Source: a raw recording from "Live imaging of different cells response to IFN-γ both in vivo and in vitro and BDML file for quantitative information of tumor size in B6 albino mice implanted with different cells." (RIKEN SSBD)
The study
Mouse tumour lines carry an interferon sensing probe and are imaged in culture and in mice. Here GAS (IFN-gamma-responsive) elements drive an mCherry-Akaluc fusion; only its luciferase light is shown. Knockouts (Ifngr1, IFN-gamma receptor; Gnaq, Gq alpha subunit) are in the implanted melanoma cells, not the hosts.

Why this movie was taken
It is one session of a series following cohorts over successive days to compare reporter light between tumour genotypes, here 5 days after subcutaneous implantation in anaesthetised B6 albino mice. Upper row: parental (left), Gnaq-/- (right); lower row: Ifngr1-/- (left), Gnaq-/- Ifngr1-/- (right). Sides are inferred, probably three positions each. Left panel: lit reference image, where strong luminescence can show. Right panel: luminescence, black-red-yellow-white, square-root scale, baseline-subtracted, lightly smoothed, fixed contrast. 109 frames, 30 s apart, 0 to 53.9 min; frames 11-18 are black filler for a pause (4.5 to 8.9 min). AkaLumine-HCl was injected intraperitoneally at about 5 min, inferred to be in the pause. Changes within the session mainly reflect substrate supply; brightness also depends on tumour size and depth. Nominally 500 µm per pixel (unverified).

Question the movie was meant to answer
Where and when does luminescence appear, if at all, and does it differ between positions or over time?

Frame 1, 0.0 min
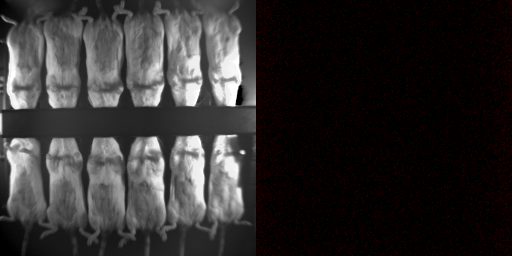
Twelve anaesthetised mice, lying in two rows with their heads toward a central bar, each carry a five-day-old subcutaneous melanoma whose cells report their own response to interferon-gamma. The hosts can make the cytokine, mainly from NK cells and activated T cells. When it binds the receptor on a tumour cell, JAK1 and JAK2 phosphorylate STAT1, whose dimers enter the nucleus, bind GAS elements and drive mCherry-Akaluc. Light then requires AkaLumine, ATP and oxygen, so the signal reflects reporter accumulated over hours or more, read out through substrate delivery.

The implanted lines test two steps. Tumour cells lacking Ifngr1 should be unable to sense the cytokine even where it is present, so their light would reveal basal or receptor-independent expression. Loss of Gnaq asks whether Gq signalling in the tumour cells alters this response or the immune attack that provokes it; the double knockout asks whether any such effect needs the receptor.

No position emits localised light now; the luminescence panel holds only scattered noise, and the glaring flanks in the reference image are lamp light. Before AkaLumine is injected, this darkness is expected in every genotype. Akaluc may already be present but lacks its substrate, so this is a baseline and says nothing yet about interferon-gamma signalling.

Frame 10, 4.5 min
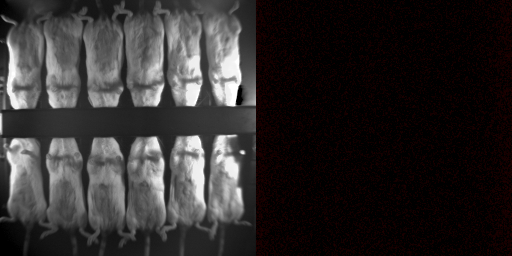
The tumours remain dark in all four genotype groups: over 4.5 minutes no position develops a localised source above the scattered noise. The mice also hold their positions, as expected under steady anaesthesia, so later light can be assigned to the same animals.

This steady darkness fits tumour cells that have not yet received AkaLumine. Any Akaluc already made by GAS-driven transcription stays silent without its substrate, and the fused mCherry is not being read here. Interferon-gamma signalling may be continuing in the receptor-bearing tumours, but it cannot be judged from these frames, and new reporter would accumulate too slowly to matter over a few minutes. The interval does show that no tissue gives a rising, substrate-independent glow, although baseline subtraction could hide a faint constant one. Localised light appearing after the injection would therefore most likely come from Akaluc using newly delivered substrate.

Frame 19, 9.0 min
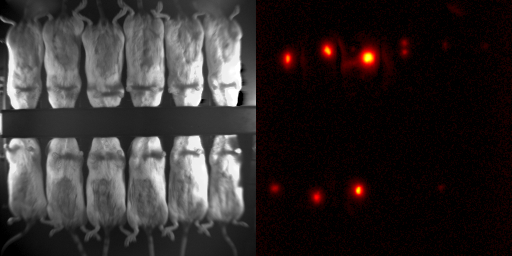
Tumour Akaluc is now oxidising AkaLumine and emitting light, which shows that the melanoma cells had already made reporter and lacked only substrate. The mice lie in slightly changed postures after the pause, consistent with handling for the intraperitoneal injection; substrate has evidently crossed into blood and reached the subcutaneous tumours within about four minutes.

All three parental tumours shine, the innermost most strongly; the haze on its neighbours' flanks is probably scattered light. The three Ifngr1-/- tumours also glow. Two are weaker than any parental tumour, but the innermost already gives more light than the outermost parental one. If the inferred sides are right, some reporter is therefore made without the tumour's interferon-gamma receptor, perhaps through leaky transcription or other cytokines, since several STATs bind GAS elements (PMC6558600). Gnaq-/- tumours give only faint foci, and just one double-knockout tumour is faintly detectable.

The Gnaq-lacking tumours emit least at this moment, with or without Ifngr1. Later injection or slower substrate arrival could explain that, as could smaller tumours or less reporter, so neither a Gnaq effect nor weaker interferon sensing is established.

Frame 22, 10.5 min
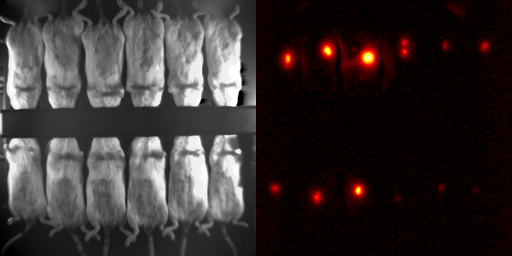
AkaLumine is still reaching the tumours, and at different times in different animals. The Gnaq-/- tumour in the outermost mouse was barely detectable at 9.0 min but brightens about twentyfold and now rivals the weakest Ifngr1-/- tumour. Its middle neighbour rises about fivefold from an equally faint start, and the innermost more than threefold. All three double-knockout tumours are now visible, though very faint, after rising two- to fivefold. The parental tumours gain less in proportion, about 1.5- to 1.8-fold, and the Ifngr1-/- tumours 1.2- to 1.7-fold, so they too are still filling.

A climb this steep within 90 seconds is too fast for new STAT1-driven transcription and translation, so existing Akaluc is probably meeting more substrate. All six late animals occupy the same half of the two rows, as expected if that half was injected later; injection order is my guess. Since that half also carries every Gnaq-lacking tumour, timing and Gnaq genotype are confounded here, and ranking should wait until each tumour has peaked.

The innermost Gnaq-/- mouse keeps two separate foci that brighten together, perhaps two nodules or one tumour with a dim, pigmented or poorly perfused centre.

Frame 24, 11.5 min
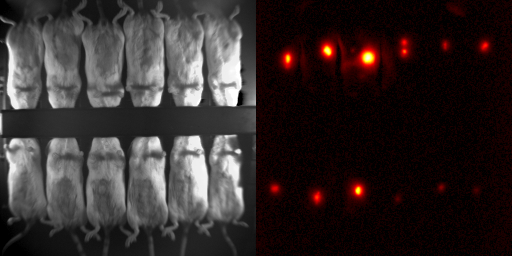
The tumours are still gaining substrate, and fastest where it arrived last. Over this minute the middle and outermost Gnaq-/- tumours brighten by more than three quarters and the innermost by about a quarter. All three double-knockout tumours gain half or more, though they remain close to the noise. The outer and middle parental and Ifngr1-/- tumours rise by 15-20 per cent. Only the innermost Ifngr1-/- tumour, at about 3 per cent, looks nearly level; the brightest parental tumour gains about 8 per cent and is nearing the top of the display scale, which will hide further rise in its core.

Slowing would be expected as AkaLumine uptake from the peritoneum comes closer to balance with its clearance and consumption, and only the best-supplied animals show it so far. The lagging mice are catching up in proportion, although the double knockouts remain the dimmest group. Less Akaluc, fewer living tumour cells or poorer perfusion could add to their delay, and light still rising cannot separate these.

The paired foci in the innermost Gnaq-/- mouse stay distinct, so they have separate sources or a persistently dim centre.

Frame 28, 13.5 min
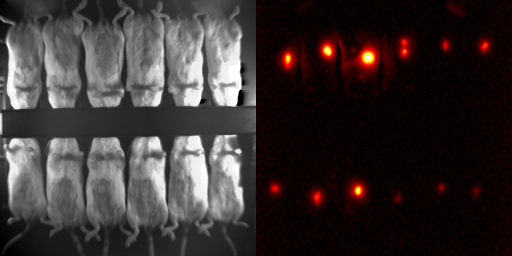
AkaLumine is still accumulating in every tumour. Over two minutes the parental tumours brighten by about 10-25 per cent and the Ifngr1-/- tumours by similar amounts. The Gnaq-/- tumours gain about 35-65 per cent, and the double-knockout tumours rise most in proportion, from half as much again in the middle mouse to a doubling in the outermost. The brightest parental tumour's core has reached the top of the display scale, so its gain is slightly understated.

No group has therefore reached a balance between substrate arrival and loss. The dim double-knockout tumours are catching up in relative terms, as slow supply predicts, yet they remain more than fourfold below the weakest Ifngr1-/- tumour. Late injection or slow absorption may account for part of that gap; fewer living tumour cells, less Akaluc per cell or poorer perfusion could account for the rest. Ifngr1-/- tumours stay clearly brighter despite also lacking the receptor, so missing interferon-gamma sensing alone does not explain the double knockout's low light. Gnaq loss may reduce tumour growth or basal reporter expression, but light without tumour size cannot distinguish these.

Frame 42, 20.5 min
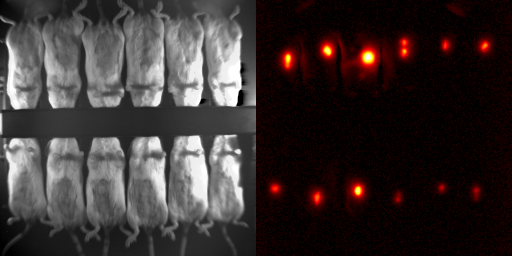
The tumours now separate into those past their best substrate supply and those still filling. Over these seven minutes the double-knockout tumours climb most: the outermost triples, the innermost rises about two and a half times and the middle one by about 60 per cent. The middle Gnaq-/- tumour nearly doubles, while its two companions and the outer two Ifngr1-/- tumours gain about half as much again. By contrast, the two brighter parental tumours crest near 15-16 min. The middle one has since lost roughly 15 per cent; the innermost is slipping slightly, although its clipped core hides part of any change. Opposite trends in animals imaged together argue against a shift in detection.

This pattern fits AkaLumine already clearing from the first-supplied mice while it is still entering the late ones, through later injection, slower absorption or slow tumour perfusion. The outermost double-knockout tumour also shows light drawn out along the body axis, probably an elongated or two-part tumour emerging as signal improves, since growth would be too slow.

Genotype gaps measured at one moment therefore depend on when each animal received substrate, as well as on Akaluc content, living cell number and depth.

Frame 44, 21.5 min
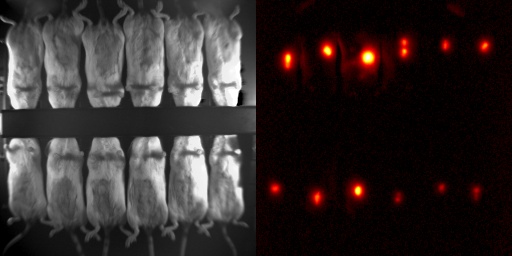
The tumours change little in this minute, but their slow trends continue in opposite directions. The middle parental tumour slips by about 4 per cent and the brightest by about 2, while the middle Gnaq-/- and the outermost and innermost double-knockout tumours gain about 6-8 per cent; the rest are level within flicker. The mice also stay in place, so posture does not explain the split.

AkaLumine supply is therefore not in one common balance. Loss probably exceeds arrival in the earliest-lit animals, while arrival still leads in the late ones. The light of the outermost double-knockout tumour remains drawn out along the body axis, which supports a real elongated or two-part tumour rather than noise.

These small changes do not report interferon-gamma signalling. Akaluc made earlier probably dominates the output, and a minute of new STAT1-driven transcription would add too little to see. The lead of the parental tumours reflects differences already present, in reporter content, living cell number, depth or perfusion, as well as earlier substrate supply.

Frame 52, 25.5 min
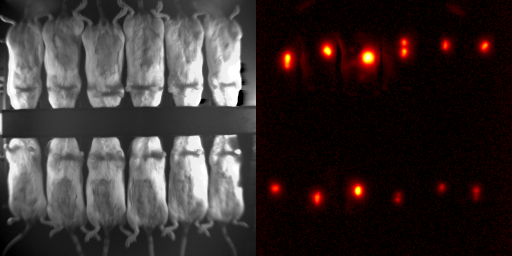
Substrate supply is now falling in the first-lit tumours and still rising in the late ones. Over these four minutes the middle and innermost parental tumours lose about 12 and 9 per cent, and the innermost Ifngr1-/- tumour about 6. The middle Gnaq-/- tumour and the outermost and innermost double-knockout tumours gain about 20 per cent, whereas the outermost parental tumour stays level. The falling group includes receptor-bearing and receptor-less tumours, so clearance of AkaLumine is a likelier cause than any change in interferon-gamma sensing.

The spread within genotypes is also informative. The innermost Ifngr1-/- tumour shines about as strongly as the two weaker parental tumours and well above its own companions, although all three should be equally blind to interferon-gamma. Tumour size, depth, perfusion or injected dose probably produces that variation, and it overlaps the difference expected from receptor loss. On day 5, light alone therefore does not show how much of the parental signal depends on interferon-gamma. The low output of all three double-knockout tumours is more consistent, but two of them are still rising and all need normalising to living tumour cells.

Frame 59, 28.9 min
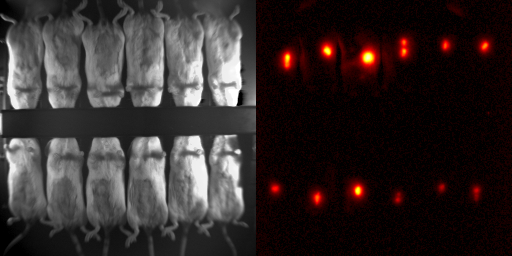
About 24 minutes after the presumed injection, the early tumours keep losing light while the slowest still gain. The outermost and innermost parental tumours and the innermost Ifngr1-/- tumour fall by roughly a tenth over these 3.4 minutes, and the middle double-knockout tumour also dims by about a tenth. Part of the fall in the parental and Ifngr1-/- tumours comes as a brief dip in the last minute, too short to be reporter turnover. The middle Gnaq-/- and the outermost and innermost double-knockout tumours rise by about 10 per cent.

In other work, light from Akaluc cells lodged in the lungs peaked about five minutes after intraperitoneal AkaLumine and then dropped, whereas subcutaneous dosing gave a plateau (PMC8803776). The early tumours here probably follow the same rise and fall more slowly, as the peritoneum empties. The late ones are probably still being supplied, so absorption differs between animals. Falling ATP or oxygen under anaesthesia could also lower light, but it would have to affect some mice and spare others.

The double knockouts now diverge among themselves, which shows that individual supply, not only genotype, shapes their readings.

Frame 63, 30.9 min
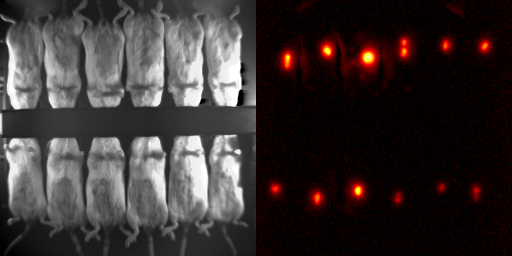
Several tumours recover briefly from their dip during these two minutes, then settle. The middle parental tumour rises by about an eighth near 29.5 min and returns to its starting level, while the other parental and the Ifngr1-/- tumours show smaller or slower rebounds; the outermost Gnaq-/- tumour stays level. The dark background and tumour positions do not shift. A change this quick is far too fast for Akaluc synthesis or loss, and could reflect blood flow, breathing or skin position; the movie does not report which.

Beneath that fluctuation the middle Gnaq-/- tumour still gains a little, and the brightest parental and middle double-knockout tumours drift down. Light need not follow substrate in proportion. In other work cultured Akaluc cells levelled off at about 20 µM AkaLumine (PMC8803776), so a well-supplied tumour could hold its light while substrate drifts, and would fade only once the level fell below saturation. Whether these tumours are near that point is a guess, because no tissue substrate level is measured.

The haze on the flank beside the brightest parental tumour keeps a fixed proportion to it, as expected of scattered light rather than separate reporter-expressing cells.

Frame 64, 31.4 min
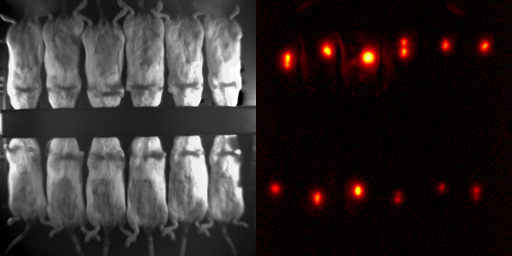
The tumours do not visibly change over these 30 seconds. Every source keeps its place and shape, and the differences are no larger than flicker. Existing Akaluc is still turning over AkaLumine, and half a minute is far too short either for new STAT1-driven reporter to show or for the slow loss of substrate to be measured.

The present pattern does sharpen one comparison. All three Gnaq-/- tumours now outshine the weakest Ifngr1-/- tumour in total light. The outermost matches the middle Ifngr1-/- tumour, and the innermost Gnaq-/- mouse, with its two foci still separate, exceeds both weaker Ifngr1-/- tumours. Losing Gq signalling and losing the interferon-gamma receptor therefore leave similar light in many of these animals, but not necessarily for the same reason: one could act through tumour growth or immune attack, the other through sensing. With about three mice per group, no tumour sizes and substrate arriving on different schedules, these cannot be told apart.

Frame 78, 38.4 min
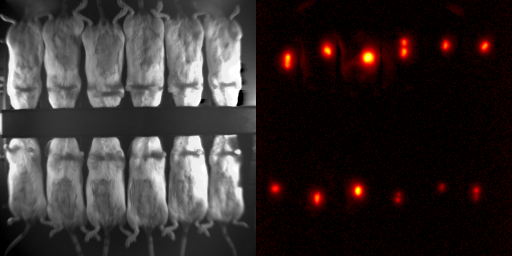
The parental tumours are clearly losing light, about 33 minutes after the presumed injection. Over seven minutes the outermost and innermost fade by about 12-15 per cent and the middle one by more than a quarter. The middle double-knockout tumour also loses more than a quarter, still well above the noise, and the innermost Ifngr1-/- tumour about a tenth. The Gnaq-/- tumours stay level within about 3 per cent and the outermost double-knockout tumour even edges up, so a common fall in detection cannot explain the loss.

AkaLumine clearance probably now exceeds absorption in the earliest-supplied animals, and their tissue level has probably fallen below what saturates Akaluc. The late-supplied animals are still near their own peak. Poorer perfusion or oxygen supply in particular mice under anaesthesia remains possible. A programme of reporter loss is unlikely, because fading tumours include receptor-bearing and receptor-less ones.

As a result the genotype gaps are narrowing: the parental tumours' lead over the Gnaq-/- tumours shrinks with no sign of a change in interferon-gamma sensing. The innermost Ifngr1-/- tumour now matches or exceeds the two weaker parental tumours.

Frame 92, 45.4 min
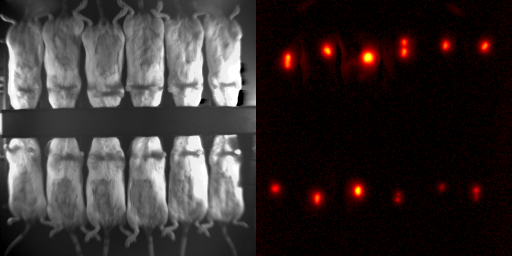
The early-lit tumours continue down from peaks long past. Over these seven minutes the three parental tumours lose about 10-15 per cent, and the brightest now gives little more than half of its maximum. The middle double-knockout tumour falls by about 15 per cent, and several Ifngr1-/- tumours and the innermost Gnaq-/- tumour dim by roughly a tenth. The middle Gnaq-/- and outermost double-knockout tumours are unchanged and the outermost Gnaq-/- nearly so.

About 40 minutes after the presumed injection, AkaLumine clearance is probably outpacing absorption in a growing number of animals. A fall in perfusion, oxygen or body temperature under anaesthesia could add to it, but neighbours that hold steady argue against a general shift in detection or baseline. Because the dimming spans receptor-bearing and receptor-less tumours, reduced interferon-gamma sensing is an unlikely cause; Akaluc loss would also probably be slower.

The haze weakening along with the brightest parental tumour supports scattered light rather than separate reporter-expressing cells. The genotype gaps continue to narrow and are still unnormalised to living tumour cells.

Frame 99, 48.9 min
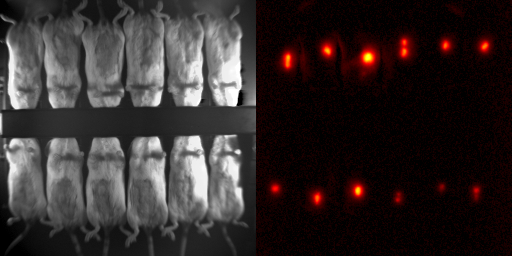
The early-lit tumours keep fading slowly. Over these 3.5 minutes the middle and innermost parental tumours lose about 8 per cent, the outermost about 4, and the innermost Ifngr1-/- tumour about a tenth. The Gnaq-/- tumours stay level. The outermost double-knockout tumour, which had held longest in its group, now slips by about a tenth, so substrate loss has probably overtaken arrival there too. The other tumours change no more than flicker.

Tumour shape holds while brightness falls. The outermost parental and outermost double-knockout tumours stay drawn out along the body axis, and the innermost double-knockout tumour appears as two weak foci like those in the innermost Gnaq-/- mouse. Split or elongated light thus occurs with and without Gnaq and Ifngr1. It probably reflects how the injected cells spread and settled under the skin, or uneven overlying tissue, rather than a genotype-specific pattern of interferon-gamma sensing.

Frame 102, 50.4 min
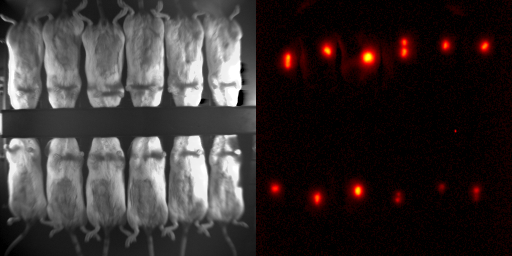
The tumours show no clear change over these 90 seconds: about 45 minutes after the presumed injection, Akaluc is still oxidising AkaLumine in all four groups. Every source keeps its place and shape. The outermost and innermost parental tumours dip by only 2-3 per cent, which fits their slow fade but is too small to distinguish from flicker over so short a time.

Tumour light also remains confined to the one implant site in each mouse. The single-time-point speck beside the central bar, near the heads, is probably a cosmic-ray hit, not disseminated tumour cells. Faint patches beyond some hindquarters in the upper row probably come from tumour light reflected by the curved surfaces behind the mice. Host tissues may be exposed to interferon-gamma too, but they lack the reporter, so their darkness says nothing about where the cytokine acts. It shows only that no second, strongly emitting tumour deposit is detectable on day 5; small or deep groups of melanoma cells could be missed.

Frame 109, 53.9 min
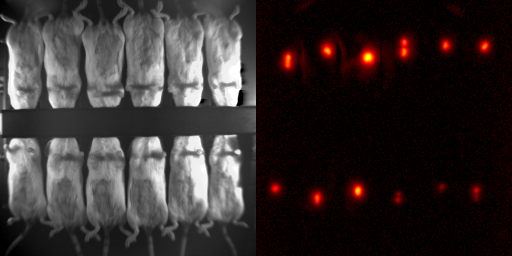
The tumours end the session with AkaLumine, ATP and oxygen still sustaining the Akaluc reaction about 49 minutes after the presumed injection, but many are well below their best. Over these 3.5 minutes the outermost and innermost parental tumours lose a further 6 per cent, the innermost double-knockout tumour falls by about a quarter, and the Gnaq-/- tumours hold. The speck beside the central bar is gone within 30 seconds and does not return, which supports a cosmic-ray hit over tumour tissue.

Across the session, all twelve tumours lit only after the pause, then rose and fell on different schedules. The two brighter parental tumours peaked near 15 min and end at less than half of that; the middle Gnaq-/- tumour climbed until about 36 min and has barely declined. The genotype gaps therefore shrank: the mean parental lead over Gnaq-/- tumours went from about eightfold at 11.5 min to twofold. The innermost Ifngr1-/- tumour now outshines two parental tumours, while double knockouts remain the dimmest. If the inferred sides are right, persistent light without the receptor shows that some reporter expression does not need tumour-cell interferon-gamma sensing. How much of the parental excess does need it remains open without living tumour-cell number, depth and delivered dose.

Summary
Host interferon-gamma should act through Ifngr1, JAK1/2 and STAT1 in the melanoma cells to drive GAS-controlled mCherry-Akaluc. Light then needs AkaLumine, ATP and oxygen, so this session reads reporter accumulated beforehand. All tumours were dark from 0 to 4.5 min, before substrate. By 9.0 min, after the pause, parental and Ifngr1-/- tumours shone while Gnaq-/- and double-knockout tumours lagged. Each tumour then followed its own rise and fall. The two brighter parental tumours peaked near 15 min, the innermost Ifngr1-/- near 18 min and the outermost parental at about 20-25 min; these ended at roughly 41-60 per cent of peak. Gnaq-/- tumours rose until about 25-36 min and kept 88-99 per cent. The outermost double-knockout tumour rose until about 35-40 min. Opposite trends in mice imaged together rule out a common detection drift and probably reflect AkaLumine arriving and clearing on different schedules; the rises are too fast for new transcription.

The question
The movie answers where and when light appears clearly, but explains the differences only partly. No localised light appears at 0 or 4.5 min. At 9.0 min tumours are lit in all four groups, and by 10.5 min all twelve are visible. Positions differ throughout, but by amounts that depend on time: the mean parental lead over Gnaq-/- falls from about eightfold at 11.5 min to twofold at 53.9 min, and over Ifngr1-/- from nearly fourfold to twofold. Double knockouts stay dimmest, about 14-fold below parental at the end. The late mice all occupy one half of the rows, so injection order may be confounded with Gnaq genotype. In the other day-5 cohort, double knockouts are again much the dimmest, but Gnaq-/- tumours are about as bright as parental ones. Light without Ifngr1, if the inferred sides are right, shows receptor-independent reporter expression. Whether genotype gaps reflect interferon sensing is not answered, without tumour size, depth and delivered dose.

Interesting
1. Parts of one tumour light on different schedules. In the outermost parental tumour, the lobe nearer the head brightens nearly threefold between 11.5 and 25.5 min and then barely fades, while the main lobe gains about a third and later halves. Uneven perfusion is plausible; two nodules with different supply could also explain it. Fairly sure of the change, not its cause. Test: a perfusion dye, then mCherry and vessel sections.

2. Double-knockout tumours diverge: the outermost rises for about half an hour and keeps 84 per cent of its peak, while the middle one peaks near 24 min and ends at about 42 per cent, always well above noise. This probably reflects dose or clearance, although tumour blood supply could contribute. Sure of the divergence, not its cause. Test: intravenous AkaLumine, plus a constitutive luciferase with a separate substrate.

3. A faint spot on the innermost parental mouse, beside its tumour, is clear at 10 min and gone by about 38 min, when the tumour still gives over 60 per cent of its peak. A small cell cluster losing substrate quickly, or light from substrate itself, could do this. Low confidence. By contrast, the patches near the upper row's hind feet are probably reflections: they recur at the same place in other sessions, and the brighter one tracks the brightest tumour. Test: tumour-free mice given AkaLumine, and masked tumours.

